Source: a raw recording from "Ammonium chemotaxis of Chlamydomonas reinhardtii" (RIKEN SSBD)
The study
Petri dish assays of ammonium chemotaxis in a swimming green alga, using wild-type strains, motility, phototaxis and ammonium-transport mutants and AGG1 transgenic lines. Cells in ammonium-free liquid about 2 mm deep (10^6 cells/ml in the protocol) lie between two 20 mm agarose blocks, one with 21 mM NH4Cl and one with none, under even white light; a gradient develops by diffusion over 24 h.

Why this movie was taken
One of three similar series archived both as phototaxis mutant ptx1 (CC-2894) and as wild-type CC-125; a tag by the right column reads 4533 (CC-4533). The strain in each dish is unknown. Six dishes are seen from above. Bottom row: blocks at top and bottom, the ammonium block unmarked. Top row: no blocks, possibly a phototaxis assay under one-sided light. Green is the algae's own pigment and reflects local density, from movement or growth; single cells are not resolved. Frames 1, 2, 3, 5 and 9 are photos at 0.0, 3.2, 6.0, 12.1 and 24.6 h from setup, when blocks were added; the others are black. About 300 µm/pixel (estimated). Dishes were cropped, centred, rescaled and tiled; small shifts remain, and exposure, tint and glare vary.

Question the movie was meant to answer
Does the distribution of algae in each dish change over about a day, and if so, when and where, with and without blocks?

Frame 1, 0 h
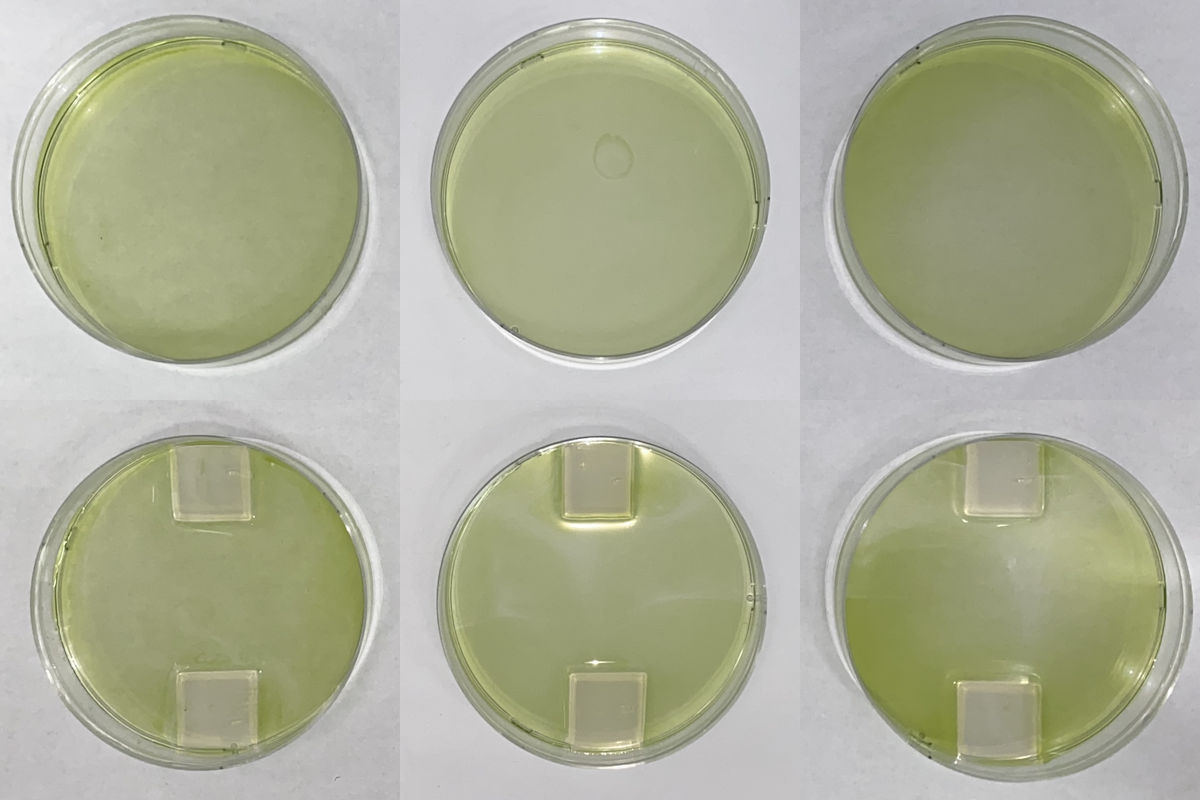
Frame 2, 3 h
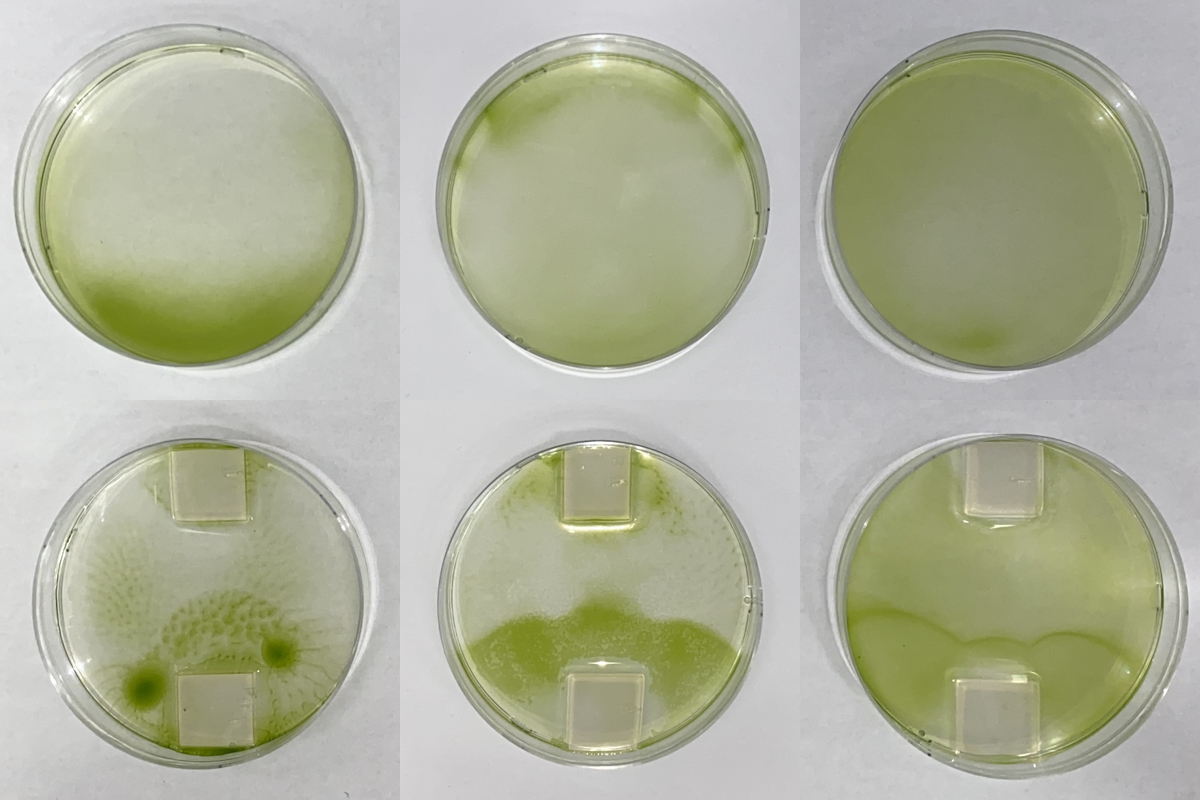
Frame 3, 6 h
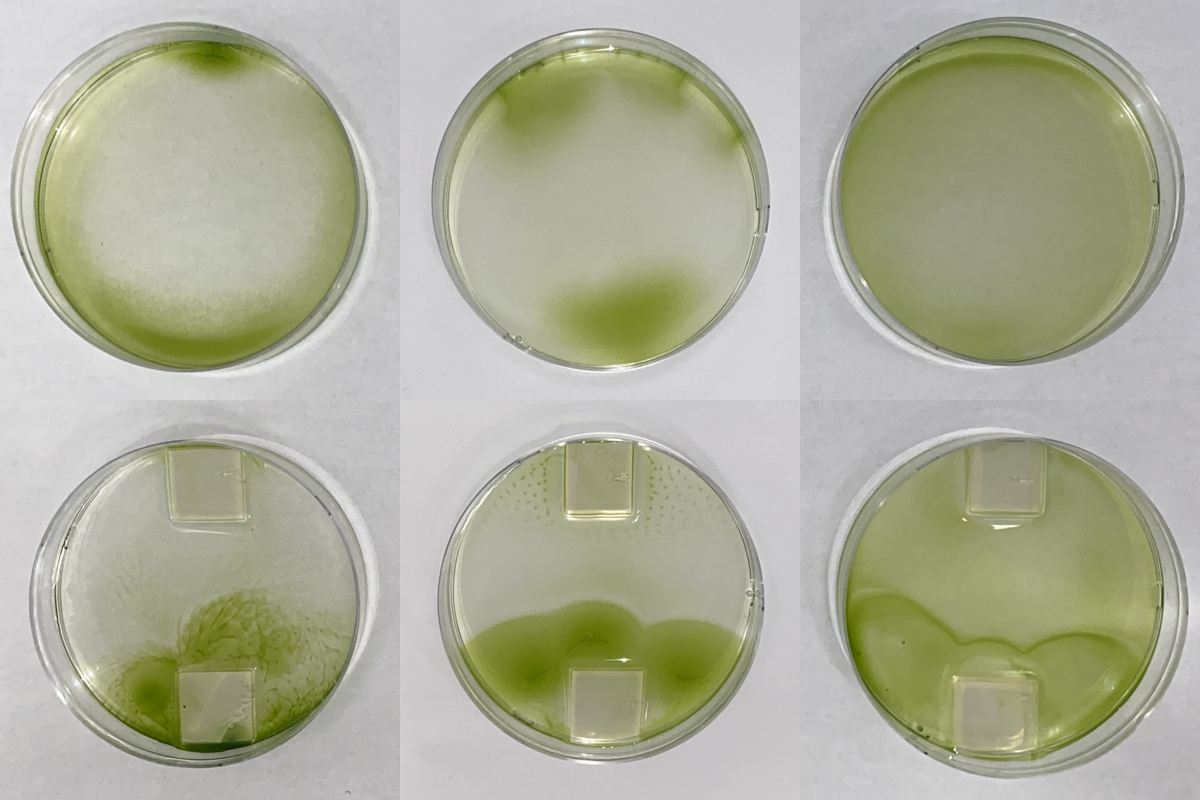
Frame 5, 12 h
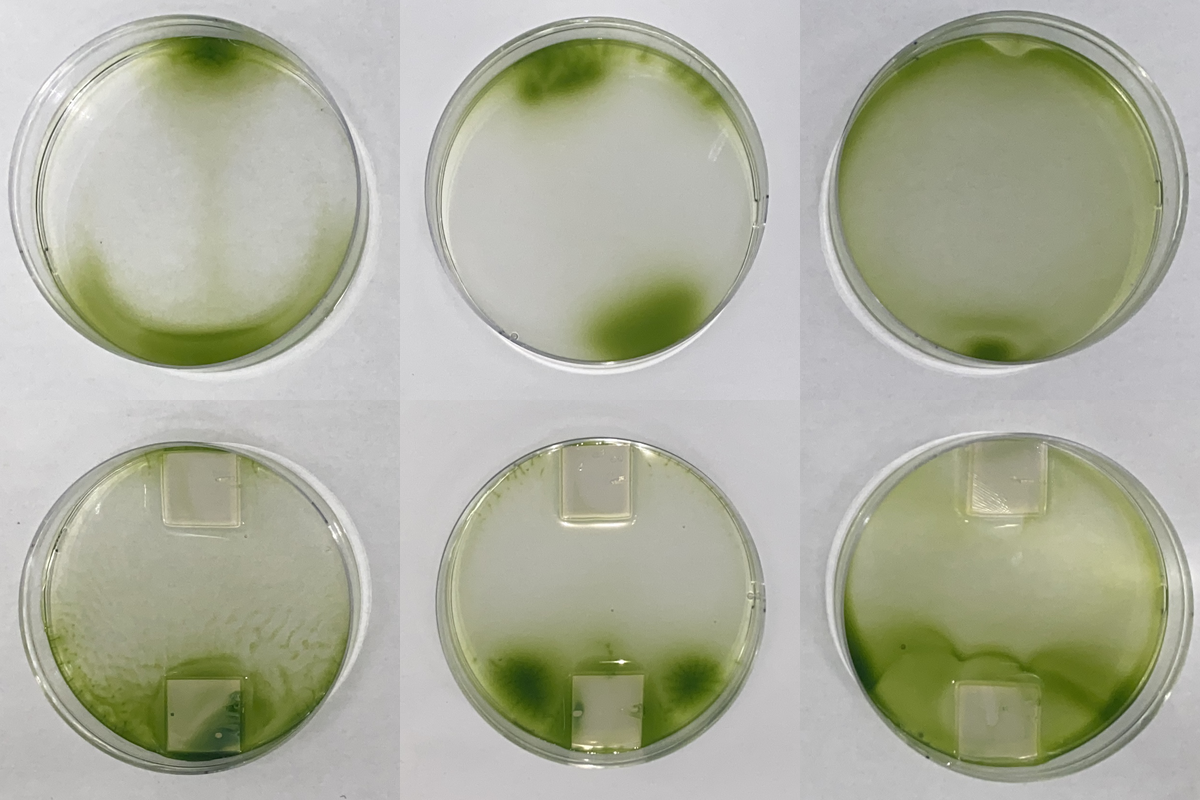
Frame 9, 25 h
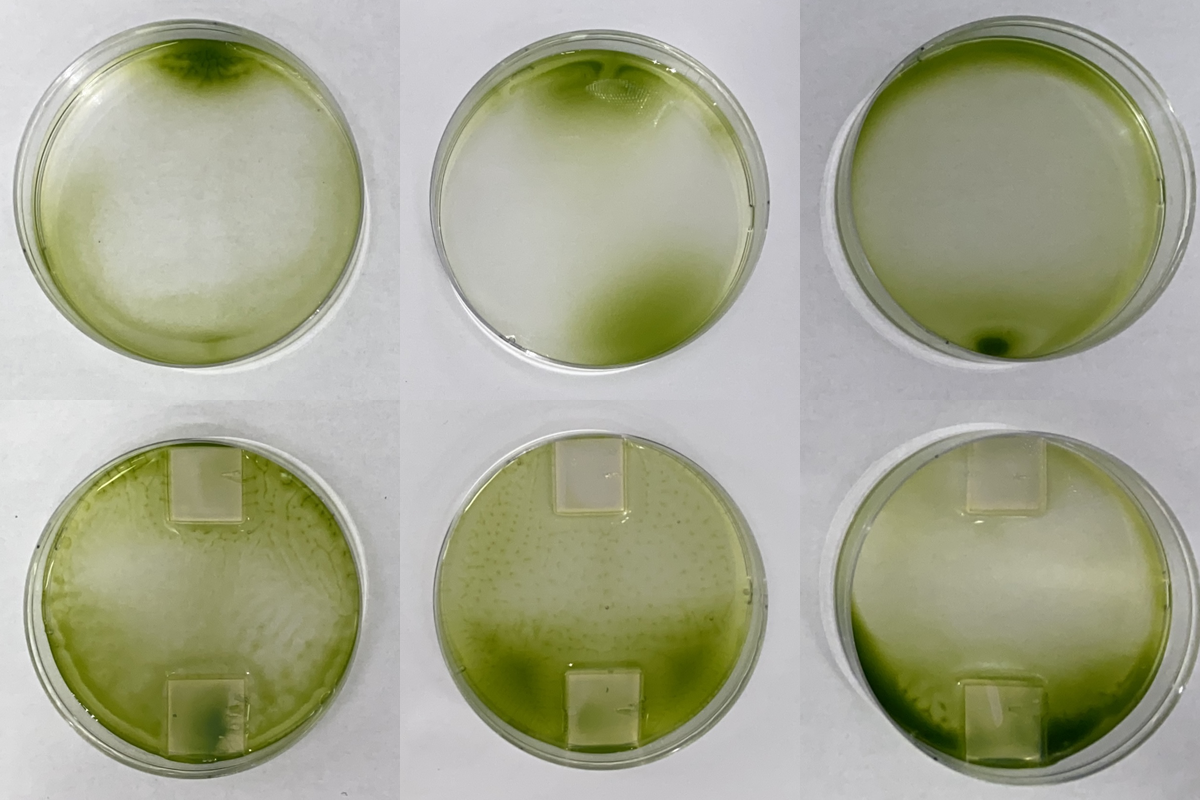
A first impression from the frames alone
Three-lobed, nearly stationary boundary shared by two dishes with different densities. Frames show: the algae form a middle lobe in front of the lower block and two side lobes, with cusps between them, in both dishes by 3 h. One population is packed inside the boundary, while the other marks it only as a thin line. The outline moves little by 6 h and is still traceable at 12 h in the right dish. Known: diffusion alone should give a rounded contour that keeps spreading, reaching typically about 0.7 cm by 3 h. Inference: salt-laden water may have slid out from the block's faces as a bottom current, leaving cusps where the sheets meet, and cells then gather at its edge or at a sensing threshold. The shared shape suggests that the block's geometry and the fluid set the boundary more than strain or density does.

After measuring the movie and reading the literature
Algae draw three-lobed outlines around a square block
Swimming algae near a square gel block gather inside or along a scalloped, three-lobed edge that can stay sharp for hours although diffusion alone should smooth it, so slow currents from the block's sides are suspected but were not tested.

Flow was never imaged, no dye, density-matched, round-block or non-swimming control was available, and my own buoyancy model produced no cusps. So the cause below is inferred; the pattern is seen.

Square agarose blocks, one loaded with ammonium, were set in shallow dishes of Chlamydomonas. Around the lower block the cells do not form a simple halo but a middle lobe and one on each side. By eye this holds in 6 of 6 centre and right block dishes over three series, and in 0 of 9 dishes without blocks. Paired notches were measured in 3 of 3 right dishes at 6 h, in only 1 of 3 at 3 h, and in no centre dish, where the tracer partly failed.

In this movie's right dish the edge is about 2.5 mm wide and moved by a median of 0.1 mm from 3 to 6 h. That stillness is not general: the other two right dishes retracted by medians of 1.0 and 2.3 mm. Nor do the two dishes share one outline; their correlation is negative. They share the number of lobes.

The first reader's distance argument fails, since diffusion can carry low concentrations 12-20 mm by 3 h. The shape argument holds: simulated diffusion gives one convex contour, and an idealised lobed patch loses its notches by 3 h. Ammonium uptake, not modelled, could hold a front still but would not obviously make lobes.

Block-driven flow is my leading explanation, at about one half. Paired tongues leave the corners of the opposite block in 3 of 9 dishes, with none at setup and none in dishes without blocks; six dishes lack them, and one shows the reverse at 12 h. If that block is the ammonium-free one, lobing does not need ammonium. The paper's dye test gave a coefficient 32 times the published one, attributed to image processing with flow set to zero. I estimate that the salt could drive currents of tens of micrometres per second. Bioconvection and a line of stuck cells remain open.

The nearest paper I opened is the source, PMC10319813, which describes central gathering followed by collective migration; I found no lobes or convection in the text read. Separate vortices from several solute-releasing walls are known from simulation, and gel-plug assays are known to mislead. What is left as new is the lobed outline and its repeat, a new case of a known kind. Cropping and rescaling could shift a dish but not create lobes visible in single photos; five snapshots cannot show how they form.

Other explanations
(a) Diffusion with chemotaxis to a threshold, perhaps with ammonium uptake by the dense cells holding the front in place: about 0.2. For: cells gather at the bottom block; simulated low concentrations reach 12-20 mm by 3 h, so the reader's 0.7 cm does not exclude diffusion by distance; uptake could explain a stalled, sharp front and was not modelled. Against: simulated contours are convex, without lobes.

(b) Cell-driven circulation (bioconvection): about 0.2, and it may combine with block flow. For: dotted plume-like patterns in centre and left dishes, a focus in each lobe at 6 h. Against: lobes also in right dishes without visible plumes. Not excluded.

(c) Fossil line of cells stuck to the floor along an edge made when blocks were placed: about 0.1. For: main right hardly moves. Against: in other2 right the middle lobe fell from 16.7 to 10.8 mm; a double line appears at 12 h in other3 right.

(d) Optical or processing artefact: under 0.05. Outlines are visible in single unaveraged photos. Cropping, tiling and rescaling could shift or stretch a dish by a few per cent, and positions were measured from the block; they cannot create lobes. Compression and glare can blur edges and affect width. Five snapshots cannot show how lobes formed or whether they moved in between.

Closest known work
Nearest opened: PMC10319813 (opened): same assay, probably same photos; attributes the pattern to diffusion and collective migration; reports the anomalous dye coefficient but does not read it as flow. Left as new: the three-lobed outline, its repeat, and the opposite-block tongues.

PMC11924236 (opened, passages): simulations where dense solute from several walls drives outward floor flow and a vortex per wall, meeting inside the chamber. Same principle; no cells, no block, smaller chamber.

PMC2857857 (opened, passages): gel-plug assays give false zones with non-motile or non-chemotactic bacteria. Same warning; no lobes, no algae.

PMC11621555 (opened, passages): same group, 3 mm lanes assumed flow-free; dye coefficient 7.5e-5 cm2/s, also above 4.4e-6. Lanes cannot show lobes.

Sapre et al. 2024, 'A Cautionary Perspective on Hydrogel-Induced Concentration Gradient Generation for Studying Chemotaxis' (title seen in a reference list; not opened): possibly the nearest precedent.

PMC12806025 (abstract opening only): bacterial bioconvection plume lattices.

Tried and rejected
Step-edge tracer in centre dishes jumped to inner foci at 6 h; replaced by an outermost-rise tracer, which still failed on parts of other2 and other3. First version crashed. No-block control for the lower outline: tracer too noisy (it found irregular notches in left no-block dishes), so judged by eye. For opposite-block tongues the same measure was run on block and no-block dishes. Non-swimming strain movie: not in the list. Searches for lobed gravity currents and agarose-dish convection gave nothing closer. Passive lobed pulse as the cause of lasting cusps: rejected by simulation for one idealised patch. Pale streaks at 0 h in main could be seams or glare; not interpreted.

